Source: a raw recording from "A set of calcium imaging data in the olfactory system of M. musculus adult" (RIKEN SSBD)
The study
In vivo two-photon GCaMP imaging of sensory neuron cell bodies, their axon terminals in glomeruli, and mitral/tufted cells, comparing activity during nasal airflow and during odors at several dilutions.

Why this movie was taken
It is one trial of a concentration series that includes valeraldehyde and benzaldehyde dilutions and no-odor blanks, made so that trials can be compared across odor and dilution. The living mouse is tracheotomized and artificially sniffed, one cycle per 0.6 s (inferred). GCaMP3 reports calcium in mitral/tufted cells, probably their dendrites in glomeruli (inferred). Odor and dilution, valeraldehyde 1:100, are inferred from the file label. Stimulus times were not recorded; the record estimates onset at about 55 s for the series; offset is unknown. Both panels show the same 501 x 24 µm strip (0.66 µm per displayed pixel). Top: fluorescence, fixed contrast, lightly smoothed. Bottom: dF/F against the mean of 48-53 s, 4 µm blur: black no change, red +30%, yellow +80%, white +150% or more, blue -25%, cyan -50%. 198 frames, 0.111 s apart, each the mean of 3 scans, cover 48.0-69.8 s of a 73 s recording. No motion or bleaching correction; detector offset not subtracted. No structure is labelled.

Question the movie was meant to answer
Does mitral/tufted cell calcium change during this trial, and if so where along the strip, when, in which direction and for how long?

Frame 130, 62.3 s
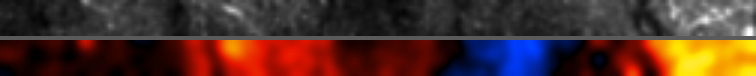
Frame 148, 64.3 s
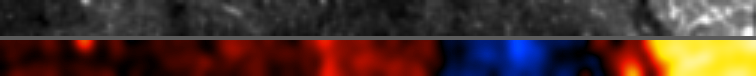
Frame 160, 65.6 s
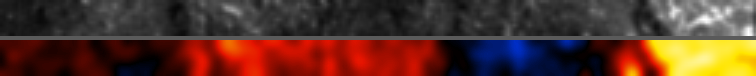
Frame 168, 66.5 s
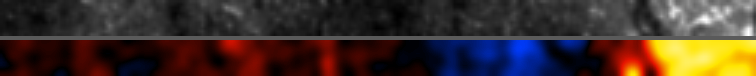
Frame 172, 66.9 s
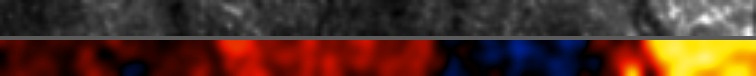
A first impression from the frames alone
The late decrease is deepest in the part that followed airflow most strongly before odor. Seen in frames: before odor the right part of this compartment is deepest in sniff troughs (51.5 and 55.2 s) and stands out in sniff peaks (54.1 s). The same part is the deepest core of the decrease at 62.3-64.7 s, while the left part falls less. The notes find that sniff pulses there shrink from about 15% to 3% and regrow as the level returns. Inference: what is lost may be the standing calcium kept up by airflow input, rather than a uniform inhibition laid on top of it, so level and rhythm disappear and return together. This goes beyond the notes, which report the dip but not its match to the resting map. Brighter processes in the core, with detector offset not subtracted, could create part of the match.

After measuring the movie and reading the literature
After odor, calcium falls most where sniffs count
After the two strongest doses of one odor, a patch of one mouse's olfactory bulb dropped below its resting calcium, and in both trials the drop was deepest in the part that had followed the sniff rhythm most strongly beforehand; why it dropped was not tested.

What cannot be shown comes first. No test here stops airflow, images sensory terminals or blocks inhibition, so the cause of the fall is untested. All counts come from one compartment in one mouse, one trial per condition.

The observation holds. Before odor, the right-hand core follows the 0.6 s rhythm about 1.6 times as strongly as the left part, and in valeraldehyde 1:100 it later falls about 1.6 times as far (-39 vs -24% gray; -20 vs -11% dF/F). A late dip occurs in 2 of 5 movies and is deeper in the core in 2 of 2; both differences lie outside 139 control windows. Brightness does not explain it: pixels of equal brightness differ, and rhythm maps from four other trials predict the 1:100 dip after removing brightness and odor rise, beyond every shifted map. Odor itself raises both parts nearly equally (ratio 1.0-1.3), so background dilution is not the main cause.

The reading that a standing, pulse-built level was lost has support. Both parts lose about three quarters of their rhythm. The ratio of dip to rhythm is the same in each, and level and rhythm recover together. The line from 1:100 predicts the 1:300 dip within about 3 points. With a 0.3-0.4 s decay, sniff transients overlap, and their loss is large enough to give the fall (inference). Airflow had not stopped, because the compartment to the left doubled its rhythm at that moment.

Several results go against it or narrow it. In 1:300 most rhythm survives and the pixel map fits poorly (partial r 0.17 and -0.05). Leaving out 1:100, level and rhythm are only weakly related (r 0.33-0.38). In 1:900 the core later rises by 12% with almost no change in rhythm, and the 1:100 line fails for benzaldehyde. Part of the joint recovery is a shared slow trend; successive changes correlate at 0.75, n=11. The profile changes in a step near x 334-340 µm, which suits two abutting units as well as one uneven glomerulus, and the dip and rhythm peaks within the core are about 8 µm apart.

The nearest opened paper, PMC8059884, already ties mitral/tufted suppression to reduced glutamate drive; PMC13116878 ties resting glomerular calcium to nasal airflow. The likely source, Iwata et al. 2017, could not be opened. What remains new is small: in this compartment the post-odor loss follows the resting sniff rhythm more than the odor response. Stopping airflow in a blank trial while imaging sensory terminals would decide between lost input and silenced dendrites.

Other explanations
1. Inhibition or shunting of mitral/tufted dendrites, or less external-tufted drive, silencing sniff-locked activity. It would remove level and rhythm in the same map, and neighbours were strongly active. Against: PMC8059884 reports that suppressive mitral/tufted signals nearly always accompany reduced glutamate. Not separable here. 0.35.
2. Two abutting glomeruli or dendritic fields with different rhythm and dip. The step near x 334-340 µm favours this over graded heterogeneity. Compatible with the main explanation, but it reduces the map match to two units that differ. 0.5 as a description of the map.
3. Uniform inhibition added to intact input. Against: rhythm falls by about 75% and the drop is uneven. The V1:900 late rise shows that level changes not tied to rhythm do exist. 0.1.
4. Brightness or offset artefact. Against: matched-brightness pixels, other-trial rhythm maps with F0 removed, offset-independent ratio. 0.05 as main cause.
5. Dilution of L by unresponsive background. Against: odor rise nearly equal (core/L 1.0-1.3) while rhythm and dip differ 1.6-1.8. Could add a little. 0.1.
6. Focus shift or movement. Up to 1 µm in y and altered texture (r 0.76) in the compartment, none at left. A multiplicative loss to 60% would leave 60% of rhythm, not 25%. No calcium-insensitive channel to settle it. 0.04.
7. Airflow or sniffing failure: excluded by the doubled rhythm at 222-283 µm.

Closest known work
Nearest: PMC8059884 (passages opened). Mouse mitral/tufted glomeruli: suppressive calcium responses nearly always come with reduced glutamate drive, and adaptation of sensory input is offered as one cause. Same: suppression as lost excitatory drive. Different: suppression scored up to 0.5 s after odor; no match to a resting sniff-rhythm map in the passages read.

PMC13116878 (passages opened): basal glomerular calcium is uneven and stable, and falls when a nostril is plugged. Same: standing calcium depends partly on airflow-evoked sensory activity. Different: awake mice, ratiometric sensor in mixed cell types, whole glomeruli, slow plugging.

PMC7378796 (passages opened): sniff-locking in sensory neurons and mitral/tufted GCaMP. Different: no post-odor loss in the passages read.

PMC7335155 (listing only): antagonistic odor interactions in sensory neurons. PMC7485133 (opened): no match to the terms.

Left as new, in one compartment: post-odor loss deeper where resting sniff rhythm is stronger, though odor rises are nearly equal.

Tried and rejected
First colour decodings used wrong stops and misstated dF/F ratios; a check decoded all stops. A check failed at registration; redone in a check. Unregistered blank and Bz maps gave r 0.35-0.38, registered 0.60-0.74. A common level-rhythm line for all trials: not supported (pooled r 0.70-0.72, but 0.33-0.38 without V1:100; fails for Bz and V1:900). Pixel-map control on trials without a dip gave partial r -0.08 to -0.39, negative because the core rises slightly late there, so the map marks where level moves in either direction. Brightness, drift, airflow failure and dilution were rejected as main causes.

Could the processing have made it? Each frame averages 3 scans (weakens the 0.6 s rhythm by about 6%, equally in both parts, calculated); the 4 µm blur affects only the colour panel and the gray panel agrees; the strip is 24 µm tall (12 rows), so unit borders outside it are unseen; the excerpt ends at 69.8 s, so full recovery is unseen. None makes a core-specific dip in two trials and not in three.

